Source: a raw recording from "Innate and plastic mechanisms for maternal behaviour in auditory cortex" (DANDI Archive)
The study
Mouse pups away from the nest emit ultrasonic distress calls, and virgin females can learn to retrieve them while co-housed with a mother and litter. The authors image calcium in excitatory or inhibitory auditory cortex neurons of female mice during tones, pup calls and tempo-morphed calls, asking how much call sensitivity is innate and how experience and oxytocin shape it.

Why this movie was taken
It is one of many recordings made to compare sound responses before and after pup experience; it was not chosen for its content. It shows a pup-naive C57BL/6 virgin before co-housing, while prototypical calls (with the most common inter-syllable interval) were played; sound times are not stored. One grey panel shows in vivo two-photon imaging of a calcium indicator (type not recorded) in excitatory neurons; a cell brightens as calcium rises with firing. The clip covers 0 to 58.62 s (230 frames, about 0.26 s apart), from raw frames 667-900 of 1220. It is a 5-frame (1.3 s) running mean, spatially smoothed, with fixed contrast, so brief events are blurred. Motion and bleaching are uncorrected, so tissue or focus shifts can also change brightness. Fine flicker is photon noise; scale and orientation are unknown.

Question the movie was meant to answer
Do excitatory neurons in a naive female's auditory cortex change activity during prototypical pup calls, and which cells?

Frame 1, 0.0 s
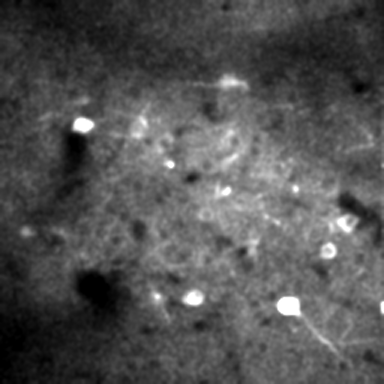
This is a patch of auditory cortex in a living, pup-naive virgin female, where excitatory neurons receive sound-driven input from the thalamus and from neighbouring cortex, shaped by local inhibition. When one of these neurons fires, voltage-gated channels admit calcium and the indicator brightens, then fades over roughly a second as calcium is pumped out. The recording asks whether prototypical pup calls drive these cells before any maternal experience; in other work, pup-call-like sounds recruit far fewer auditory cortex neurons in naive females than in mothers (PMC5830453).

At the start, most labelled cells look quiet: faint rings sit barely above a diffuse haze of neuropil, the mixed dendrites and axons of many neurons. Two neurons beside a dark, probably vascular, channel have bright cytoplasm around a darker nucleus, the usual pattern for an indicator kept out of the nucleus. A few others look filled solid, one trailing a long neurite. These may be caught in the middle of a strong burst, or may carry heavy indicator expression or indicator in the nucleus; because they saturate the display, a dark nucleus or a further rise would be hidden. Unlabelled dark gaps are probably blood vessels and their shadows. A single frame cannot separate firing from expression level, so this is only the baseline against which changes will count.

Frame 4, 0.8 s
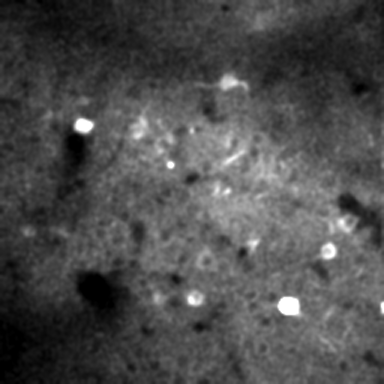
Some neurons that begin the clip brightly lit are probably already losing calcium after firing, while a small movement of the tissue blurs finer detail. The neuron that looked solidly filled, farther from the vascular channel, drops out of saturation and shows a ring around a darker centre. Its filled look was therefore probably display saturation hiding a dark nucleus, not indicator inside it. The cell against the channel dims, its neighbour stays steady, and two somata remain saturated. Such different rates suit separate cells clearing calcium better than one movement shared by all of them.

The saturated cell's neurite fades while its soma stays clipped. A thin dendrite has little volume and clears calcium quickly, but it is also the structure most easily lost to a small change of depth; in other cortex, micron-sized boutons change brightness strongly with a few microns of axial motion and cell bodies relatively little (PMC7318612). The tissue does move sideways here, by about a tenth of a soma's width, and a faint ring neuron with a dark nucleus becomes clearer, so some change of depth is likely too. Most dark nuclei nevertheless hold their places. The smooth fading partly reflects the running mean. Without sound times, this activity cannot be tied to calls.

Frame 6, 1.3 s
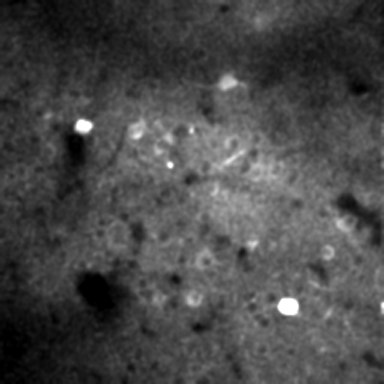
Several neurons continue to lose calcium, each at its own pace, as a slight early movement of the tissue dies away. The ring neuron near the vascular channel, steady until 0.8 s, now loses much of its brightness, its neighbour dims further, and the ring cell farther from the channel falls well below its starting level. Each stays in its place and two show a dark nucleus, as expected when cytoplasmic calcium is pumped out after a burst. The two saturated somata stay clipped and could be falling unseen. Staggered decline of this kind is hard to get from one displacement, which should dim its victims together.

The small bright profiles in the central neuropil fade and the neurite-bearing cell loses more of its process. These could be active dendrites clearing calcium, though such thin structures also vanish with a small change of depth. Movement does contribute: faint rings with dark nuclei sharpen near the bright straight process and in the cluster beside the fine dark vessel, probably as the tissue settles. The burst itself came at or before the first frame, so its onset was not recorded and no call-evoked rise can be judged.

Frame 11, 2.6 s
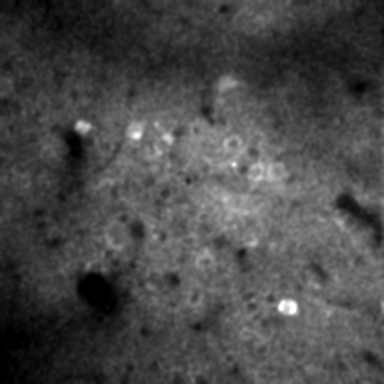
The last of the brightly lit neurons begin to clear calcium, and the tissue comes nearly to rest. Both saturated somata fall below the display limit, the one at the tip of the upper vascular gap slightly ahead of the other, which starts to reveal a darker centre. Both hold their positions as they dim, so calcium extrusion after strong firing is the likeliest cause, and the second cell probably excludes indicator from its nucleus. Their later fall, compared with the ring cells by the vascular channel, may mean a stronger burst or simply a longer time spent above the display limit.

Two neighbouring ring neurons and a third near the straight process sharpen around dark nuclei, and the ring outlines now change little from frame to frame. This is the end of the small movement seen at the start. The straight process breaks up by about 2.0 s and a bright dot follows near its old course; a neurite losing calcium unevenly would look like this, as would one crossing the plane steeply.

The neuron beside the fine dark vessel grows slightly brighter along one side as the view settles, which is no sign of firing by itself. No change can be assigned to a call.

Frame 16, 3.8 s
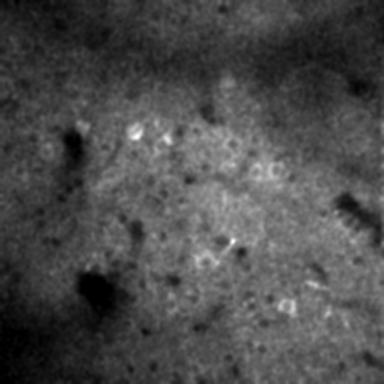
The most strongly lit soma goes on clearing calcium in place, the clearest decay so far. From saturation at about 2.3 s it dims smoothly, with a time constant near 1.4 s once averaging is included, and by 3.8 s it is a ring around a dark nucleus with the same centre. This neuron therefore probably excludes indicator from its nucleus, and the early suggestion of nuclear filling looks wrong for it. A smooth fall to a resting ring is what calcium extrusion after a burst predicts; in GCaMP6s neurons of mouse cortex the fluorescence halves in roughly 0.4-1.8 s (PMC4177405), although the indicator here is not recorded. The soma at the upper vascular gap fades in parallel.

A neurite lights up from about 3.3 s as a thin process with a bright end, running between two dark gaps toward a ring neuron, though the frames do not show whether it belongs to that cell. A short process beside the curved vessel and a spot below it appear at the same time. Neighbouring nuclei and vessels hold their places, so dendritic calcium is a good explanation, but thin processes remain the structures most easily mimicked by a slight focus change.

The neuron beside the fine dark vessel stays bright without a clear further rise, giving no support for a call response.

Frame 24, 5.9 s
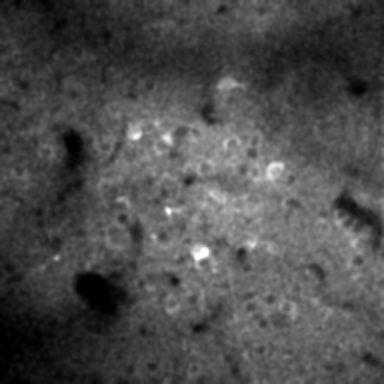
Two neurons fire, most probably, at the end of this interval: calcium rises abruptly and in the same few frames in two separate cells. One member of the paired ring neurons brightens by 5.6 s and further by 5.9 s, holding its place while its partner stays dim. A soma beside the lower-central ring neuron goes from rest to near saturation between 5.6 and 5.9 s; that ring's dark nucleus persists, so the flare probably belongs to a separate, overlapping cell. The dark nuclei and vessels around them do not move, which argues strongly against a new focal depth and for action potentials opening calcium channels.

Smaller signals come first. The neurite between the dark gaps peaks near 4.1 s and fades by 4.9 s, and the short process by the curved vessel goes with it. The branched profile near the upper dark band strengthens, and a bright central spot and a small process tip rise to a peak near 5.4 s. Brief calcium in dendrites or axons would do this. The neuropil is also brighter than at 2 s, so activity in the surrounding fibres may be raised more broadly.

Joint onset points to shared input. Without sound times, spontaneous firing remains as plausible as a call response.

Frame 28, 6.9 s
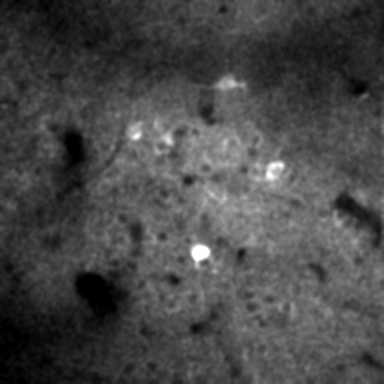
The two neurons stay strongly active together, and the tissue around them is still, so sustained calcium from continued firing is the likeliest reading. The flaring soma saturates by about 6.1 s and holds there to 6.9 s; clipping hides its true peak. The paired ring neuron peaks near 6.7 s as a thick, uneven rim around a persistent dark nucleus, then starts to dim. The small dark nucleus beside the flaring soma stays sharp and in place, as do most other nuclei and all the large vessels. A soma carried into focus by moving tissue should not arrive while everything around it keeps its form.

The lack of decay in the flaring soma does not weaken the case: repeated spikes add calcium faster than it is pumped out, and a heavily labelled cell would remain above the display limit well into its fall.

Around them, the bright central spot and the process tips fade by about 6.4 s, earlier than the somata, as small processes often do when calcium clears. The soma near the upper dark band gains fine lateral processes, probably because its own calcium rises and fills its dendrites. Whether a call drove this joint firing cannot be told.

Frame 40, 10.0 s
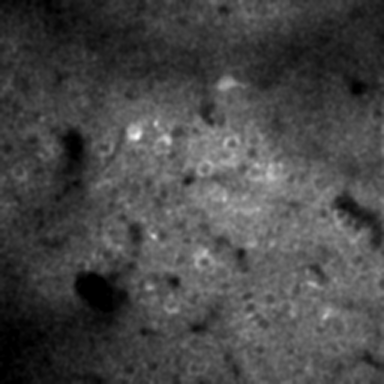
Both active neurons clear their calcium, completing a joint transient that started near 5.6 s. The flaring soma stays near saturation until about 7.9 s, is at half its height by 9.2 s and reaches its resting level by about 10 s, leaving the neighbouring ring neuron with its dark nucleus unchanged. This is the decay awaited earlier, and it happens while the surrounding nuclei and vessels hold still. Once out of saturation it falls with a time constant near 0.8 s, in the range expected for calcium extrusion and a slow indicator.

The brighter paired neuron drops by 7.4-7.9 s, rebounds slightly at 8.4 s and then fades too. The rebound suggests a second, smaller bout of firing that the clipped soma could have shared unseen.

The branched profile near the upper dark band stays bright until about 9 s and fades with them, so it may belong to the same active group. A bright process beside the curved vessel and a spot below it reappear together near 9.7 s, as they did at 3.3 s; they probably belong to one intermittently active neurite or to cells driven together. The quiet ring neurons look clearer as the bright cells fade, with little change in their own signal. Firing in the two cells is now the better explanation, but its link to calls is unknown.

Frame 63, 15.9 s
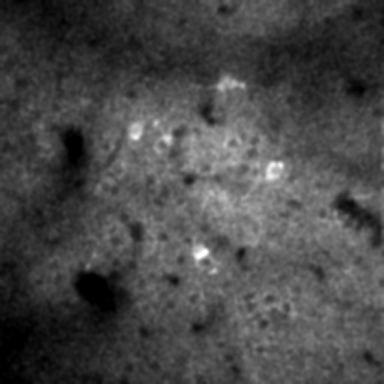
Two different groups of neurons fire in turn during the last two seconds of this interval, after a quiet spell from about 11 to 13 s. First, a neuron beside the upper left-hand vascular gap rises from rest at about 13.6 s, peaks near 14.5 s with a short process pointing toward the gap, and is nearly gone by 15.4 s. A small bright spot near the lower edge of the tissue rises and falls with it, and the lower-cluster ring and a cell near the elongated vessel brighten weakly.

Then, by 15.6 s, the soma beside the lower-central ring neuron flares again and one member of the paired ring neurons brightens around its darker nucleus. These occupy the same places as the two cells that fired together near 5.9 s, ten seconds earlier. Nuclei and vessels keep their positions throughout, so repeated joint calcium entry is much more likely than tissue returning to one depth. Shared input is the simplest reason for their coupling.

The branched profile near the upper dark band, dim since about 12 s, brightens with the second group, as it did around the first flare, so it probably joins the same active set. Sounds repeated at intervals could recruit such groups, but so could spontaneous cortical activity; without sound times neither can be chosen.

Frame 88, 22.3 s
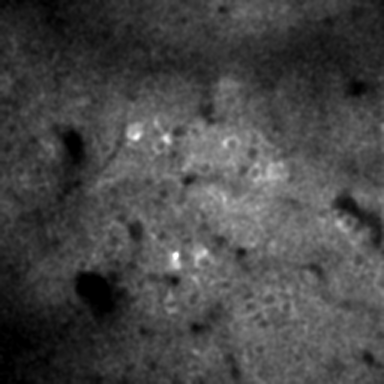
The two co-active neurons clear their calcium together, rest for a second, then fire together again more weakly. Both stay bright from 15.9 to about 18.2 s, the soma fullest near 16.6 s and the paired neuron showing two peaks, at 16.6 and 17.7 s, so firing was probably repeated. Half of the signal is lost by 18.9-19.2 s and both are faint by 20.2 s, while the ring neuron's dark nucleus remains. From 21.0 to 22.0 s both rise again, to about half or less of the earlier height, and are falling at 22.3 s. Two rises in step within six seconds strengthen the case for shared drive.

The second rise is joined by a neuron against the elongated vessel and, most strongly, by a compact profile next to the flaring soma, which appears near 20.5 s and peaks at 22.0 s. This is probably a third active cell or a thick dendrite. A short central neurite lights along one course at about 18 and again at 21-22 s, as an active process would. The branched profile, though bright with the first rise, does not rise with the second, so its coupling is loose.

Dark nuclei and vessels stay in place throughout, so focus explains little of this. No change can be assigned to a call.

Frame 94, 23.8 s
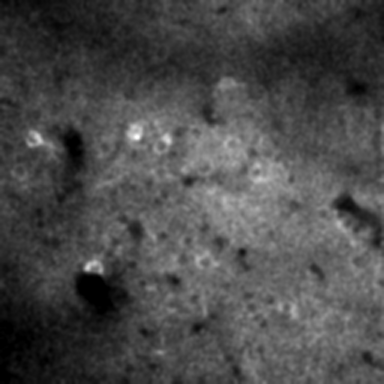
Two neurons on opposite sides of the left-hand tissue take up calcium together, most probably because both fire. Between 23.3 and 23.6 s, one beside the upper left-hand vascular gap and one at the edge of the large dark vessel appear as rings around dark nuclei, and both brighten steeply to 23.8 s. The first shows the same short process toward the gap, in the same place, as the neuron that fired at 14.5 s, so it is very probably that cell active again about ten seconds later. The small spot near the lower edge that rose with it then rises with it now. A recurring set of cells and processes points to shared input.

The vessels and the dark nuclei between these cells do not move, so a change of depth is a poor explanation for such selective brightening.

The earlier group goes quiet at the same time. The soma and the paired neuron that rose near 21.7 s are back near rest by 23.0 s, and the compact profile beside the soma passes half its height by about 23.3 s, before the new rings peak. Each group thus rises without the other. A call could have triggered the new burst, but so could spontaneous activity; sound times would be needed.

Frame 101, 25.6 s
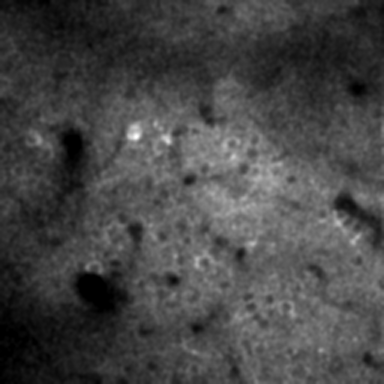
The two neurons beside the upper left-hand vascular gap and at the edge of the large dark vessel complete a joint transient, most probably a shared burst of calcium entry followed by clearance. Both brighten until 24.6 s, the first nearly filling in, and pass half height at 25.1-25.3 s. By 25.6 s each persists in place as a faint ring around a dark nucleus. Their fall has a time constant near 0.7 s, close to that of GCaMP6-type indicators in other cortical neurons (PMC4177405) even with some averaging included. A cell leaving the plane would lose its outline; these keep theirs.

The event reaches beyond the two cells. The small spot near the lower edge peaks at 24.3 s, several scattered spots and rings among the lower neurons brighten briefly, and the neuropil is about a tenth brighter than at 23 s before it falls again. Many fibres and cells were probably active together, with only two strongly lit somata in this plane. The soma and paired neuron of the other group stay quiet, so this is a selective assembly and not a general brightening of the whole field.

The nuclei and vessels hold still throughout. Shared firing is well supported, but no link to calls can be made.

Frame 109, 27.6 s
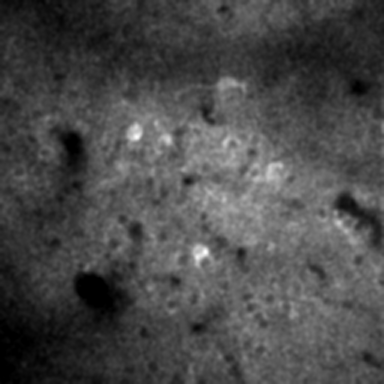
The soma beside the lower-central ring neuron and one of the paired ring neurons start to fire together once more, their fourth joint rise if the weaker one near 21.7 s is counted. Both are at rest at 26.6 s; both have begun to climb by 27.1 s, and the soma flares between 27.4 and 27.6 s with the neighbouring nucleus still dark. The branched profile near the upper dark band brightens with them and shows a long, thin lateral process, probably a dendrite filling with calcium. Nuclei and vessels elsewhere keep their places, so a common input recruiting one set of cells again is more likely than tissue returning to one depth.

The other group finishes its own decay: the rings at the edge of the large dark vessel and beside the left-hand vascular gap reach their resting level by about 26.6 s. The two groups therefore alternate, about three seconds apart here, and each is silent while the other is active.

The large joint rises have come about 10-12 s apart, near 5.9, 15.9 and 27.6 s, with the smaller one between. Repeated sounds could produce such a rhythm, but the intervals are uneven and spontaneous cortical activity can also recruit the same cells. Without sound times, that remains a guess.

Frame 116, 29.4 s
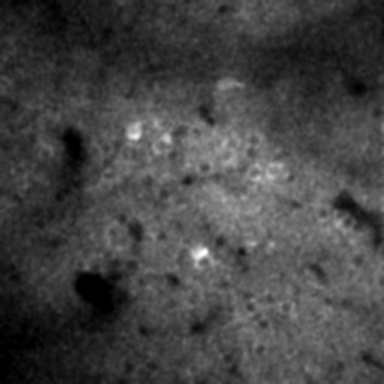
The two co-active neurons reach the peak of their joint burst and begin to clear it, within a wider wave of activity. The soma beside the ring neuron saturates by 27.9 s, stays full until about 28.9 s, then shrinks, uncovering its neighbour's dark nucleus by 29.4 s. The paired neuron peaks sooner, at 28.2 s, and is close to rest by 29.2 s, so it probably fired less. Its partner barely changes and only looks clearer as its bright neighbour fades.

At 28.2-28.4 s the branched profile and a neuron against the elongated vessel also peak, thin crossing neurites show in the centre, and the neuropil is about a tenth brighter than at 27 s. By 29.4 s the neuropil is back at its quiet level and the neurites have gone. Such a brief, field-wide rise suits many axons and dendrites carrying calcium together, with a few somata in this plane firing hard enough to stand out. Thin processes fading before the soma fits their faster clearance.

The dark nuclei and vessels hold their places through rise and fall, so depth movement is not needed to explain it. Shared drive is likely, whether from sound or from the cortex's own activity; no call response can be assigned.

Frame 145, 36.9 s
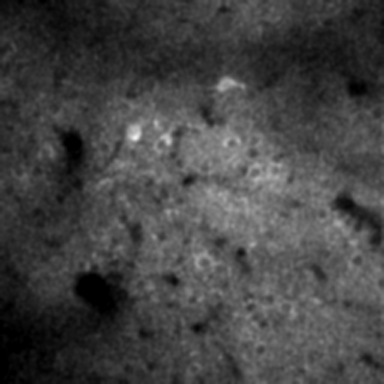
A neuron against the elongated dark vessel fires a burst near 34 s, then clears its calcium in place. It is at rest at 33.3 s, reaches half height by 33.8 s, peaks at 34.6 s around a persistent dark nucleus, is half down by 35.6 s and is near baseline by 36.9 s. A short neurite near the curved vessel and a spot below it light together at 34.6-34.8 s and are gone by 35.6 s. The same pair of structures lit at 3.3 and 9.7 s, so they are probably one intermittently active neurite or two linked processes. Most nuclei and all large vessels stay put, which makes calcium entry far likelier than a new depth.

The soma beside the lower-central ring neuron is near rest by 30.7 s and stays dim for the rest of the interval, with the ring's dark nucleus still visible. The branched profile peaks with the vessel neuron at 34.3 s and again, more strongly, at 36.6 s without that soma. Its earlier coupling to the soma is therefore loose, as expected of cells that share only part of their input.

Between these events the tissue is quiet: from 30.7 to 33.3 s no soma flares and the neuropil is low. No call response can be assigned.

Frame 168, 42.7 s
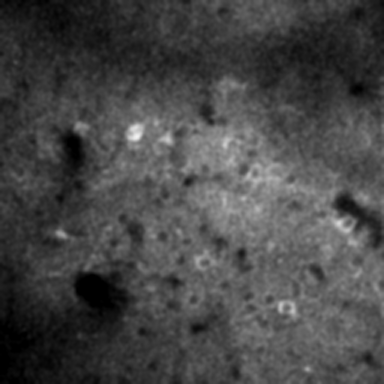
After about four quiet seconds, several excitatory neurons start to take up calcium together near 42.5 s, most probably because they fire as a group. From 37.9 to 41.7 s the branched profile is faded, the upper and paired ring neurons keep their dark nuclei with no flare, and the neuropil is at one of its lowest levels. Most cells here are therefore quiet or firing too little to register.

Between 42.2 and 42.7 s, a neuron against the elongated dark vessel, one in the lower cluster and one at the tip of the upper left-hand vascular gap all begin to brighten, with a short neurite near the left edge. The first two are rings around dark nuclei that were faintly visible beforehand in the same places. All three somata were among the cells brightly lit when the clip began, and the first also fired near 34.6 s. It is not the neuron that rose near 24 s, which lies at the large dark vessel.

The dark nuclei and the paired and lower-central ring neurons look as they did before the rise, and unlike their blurred form at the start, so tissue returning to that early position is unlikely. Renewed firing in a recurring set of cells fits better. A call response remains unproven.

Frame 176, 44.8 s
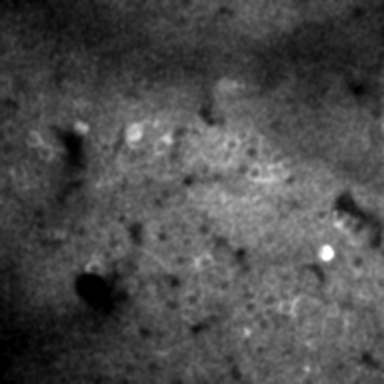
Two groups of neurons fire in succession here, and one cell is driven to saturation. The neurons at the elongated vessel, in the lower cluster and at the tip of the upper left-hand vascular gap peak together at 43.5-43.8 s, then dim in place. A neuron between the elongated and curved vessels rises with them but later and longer: a faint disc at 42.7-43.0 s, it climbs steadily, saturates by about 44.3 s and is still full at 44.8 s. Its neighbours' nuclei hold their places as it does so, one of the better cases for real calcium entry. It matches in position a ring neuron that was bright at the start. Its filled look even before saturation may mean the plane now cuts its edge, or that some indicator lies in its nucleus.

From 44.0-44.3 s, as the first cells fall, rings brighten beside the upper left-hand vascular gap and at the edge of the large dark vessel, with the small spot near the lower edge. This is the same set that fired together near 24.6 s, now weaker. Its return about 20 s later, close to a second after the other group, suggests separate assemblies recruited in sequence. The neuropil is brighter too. No call link can be made without sound times.

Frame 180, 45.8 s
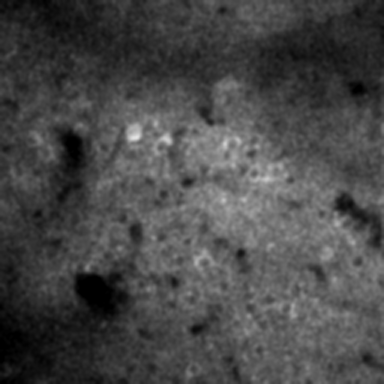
The strongly active neuron between the elongated and curved vessels clears its calcium after its burst. Its soma leaves saturation just after 44.8 s, is at half height by 45.6 s and is a faint, slightly uneven disc at 45.8 s, keeping its place and width while both vessels stay put. A small signal above rest still remains at 45.8 s, as expected of calcium being pumped out, though the running mean also smooths the fall.

The neurons beside the upper left-hand vascular gap and at the edge of the large dark vessel run behind it. They go on brightening until 45.3 s, when the other cell is already dimming, then begin to fall, and the small spot near the lower edge declines as well. Cells rising while others fall rules out a single change of overall brightness, and the steady nuclei argue against a single change of depth. The lower-cluster ring and the cell at the tip of the vascular gap finish their decay from the peak near 43.5-43.8 s.

The upper bright somata and the paired ring neurons keep their form through all this, with no flare. The order of the events is consistent with activity passing from one set of neurons to another, but whether a call set it off is unknown.

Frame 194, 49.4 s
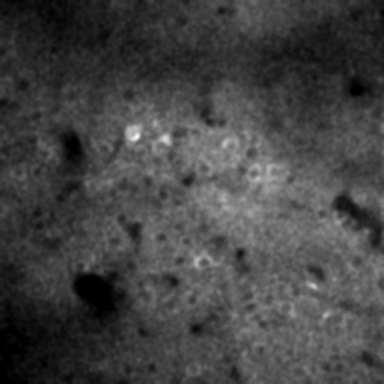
The excitatory neurons are mostly quiet here: over about 3.5 s no soma flares, so any firing is too weak or sparse to register, or happens in cells outside the plane. The recently active neuron between the elongated and curved vessels dims smoothly to background by about 47.4 s, leaving no resting outline. A cell with little indicator at rest would disappear like this once its calcium is cleared, and its vessels and neighbouring nuclei have not moved. The neurons at the left-hand vascular gap and the large dark vessel reach rest over about the same time.

Small signals continue. The neuropil brightens modestly near 47.5 s, when the quieter of the paired ring neurons rises slightly around its nucleus and a short process near the lower-central ring neuron glows, so weak activity may pass through the fibres without a strongly driven soma.

By 48.9 s a short, bright profile appears beside the curved vessel and lasts to 49.4 s, with a smaller arc below it. The same pair lit together at 3.3, 9.7 and 34.7 s, which makes an intermittently active neurite likelier than a cell edge grazed by chance. The tissue slides sideways very slightly, by less than a tenth of a soma, too little to explain these changes. No call response is shown.

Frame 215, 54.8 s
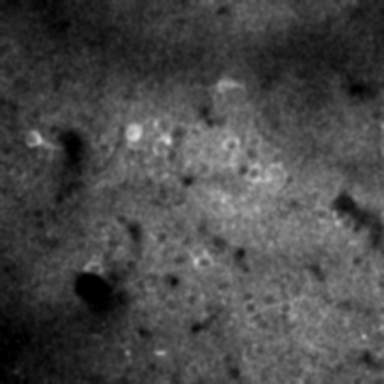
Two neurons, one beside the upper left-hand vascular gap and one at the edge of the large dark vessel, take up calcium together by 54.8 s, almost certainly the same pair that rose near 24.6 and 45 s. Neither stands out at 53.8-54.3 s. By 54.8 s the upper one has a bright rim, a dark nucleus and its process reaching toward the gap, while the lower one forms a weaker ring against its vessel. Small bright spots near the lower edge of the tissue appear with them, as they did at 14.3, 24.3 and 44.8 s. The upper neuron has thus started to fire at about 13.6, 23.6, 44.3 and 54.5 s, close to multiples of 10.2 s, with one turn missed near 34 s.

Such a schedule would suit a sound repeated at fixed intervals that does not always succeed, or a slow rhythm of the cortex itself. Four events are few, and without sound times this is only a lead.

Before this the tissue is quiet: the profile beside the curved vessel has gone by 50.2 s, the neuropil stays low from 50 to 54 s, and the branched profile returns gradually from about 52 s. Nuclei and vessels hold their places. The lower-central and paired ring neurons do not flare, so the recruitment is selective. No call response is shown.

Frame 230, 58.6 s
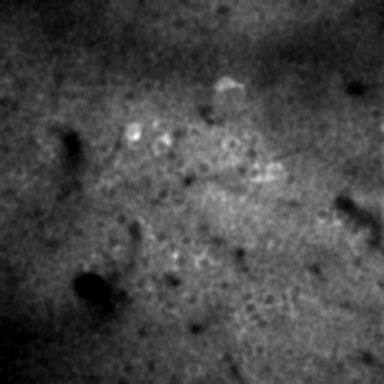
One group of neurons clears its calcium and another takes over in the last seconds. The neurons beside the left-hand vascular gap and at the large dark vessel peak near 55.3 s, pass half height by 56.1 s and are close to rest by 56.8 s, with the small spots near the lower edge going too. They fade from a peak through a faint ring without moving, as they did after 24.6 s, which fits calcium clearance.

One of the paired ring neurons then fires: its rim is brightening by 56.6 s, peaks at 57.6 s around a darker nucleus and has lost most of its signal by 58.6 s, though it is still above rest. It is the same member of the pair as before. The soma beside the lower-central ring neuron rises in step with it, but only to about a fifth of its earlier flares, so the two remain coupled in time while their strengths vary. The branched profile brightens with them to 57.9 s. A compact profile beside that soma, which also followed the joint rise near 22 s, is climbing when the clip ends.

Nuclei and vessels stay in place. The clip ends with clear, sparse firing in recurring groups of cells but no demonstrable response to pup calls; that would need sound times.

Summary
Excitatory auditory cortex neurons combine thalamic and local cortical input. Firing opens calcium channels, brightening the indicator until calcium is cleared. Most cells here looked quiet, and a few fired in recurring groups. Several neurons were brightly lit at 0 s and cleared their calcium in place over about 1-6 s, during a small movement that was largely over by about 3 s. A soma beside a lower-central ring neuron and one of the paired ring neurons then rose together near 5.9, 15.9, 21.7 and 28 s, and unequally near 57 s. Neurons at the upper left-hand vascular gap and the large dark vessel rose together near 24.6, 45.3 and 55.3 s, the first also alone near 14.5 s. A third set, lit at the start, rose again at 43.5-44.5 s.

The tissue was steadier than brightness alone suggests. After the first seconds about nine in ten dark nuclei kept their place at any moment, vessels did not move, and two other recordings from this mouse show the same anatomy. The cells bright at 0 s therefore returned near 43.5 s by firing again, because the surrounding rings then looked as in the steady period and not as at 0 s. Thin processes can still be altered by slight focus changes.

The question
These neurons do change activity while the calls are being played, but the movie does not show whether the calls cause it. Sound times are missing, so no cell can be named a responder. The neurons that clearly fire are those named above, one against the elongated vessel (34.6 and 43.5 s) and one between the elongated and curved vessels (44.5 s). Their rises are fast, fall with time constants of roughly 0.7-1.5 s and leave surrounding nuclei unmoved. Equally, the quiet stretches (37.9-41.7 and 50-54 s) do not show that naive cells ignore calls. Stimulus times and repeated trials would settle it; a calcium-independent label would exclude small focus effects.

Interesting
1. *Separate groups of neurons fire as units.* After 4 s, traces correlate at 0.8-0.9 within the soma and paired-neuron group and within the left-hand group, but near zero between them. The soma and paired neuron also rise together in the recording made during tones, so their coupling is not specific to calls. Shared input or mutual connections could bind them. Confidence is high for the grouping and low for its cause. Record silent periods, and stimulate one member to see whether the others follow.

2. *The left-hand neuron starts to fire near 13.6, 23.6, 44.3 and 54.5 s, close to multiples of 10.2 s.* A repeated sound that sometimes fails would do this; in other auditory cortex work, repeats of one sound recruit different ensembles (PMC12685297). Four events are few, and the whole field shows no such period. Confidence is moderate for the timing and low for the cause. Align it with sound times.

3. *An upper soma stays bright throughout, while most neighbours are faint rings.* It is also bright in both other recordings from this mouse, which favours high indicator expression or high resting calcium over a passing burst. Confidence is high for its persistence and low for the reason. Compare it with a structural marker, check nuclear filling in a depth stack and record its spikes directly.

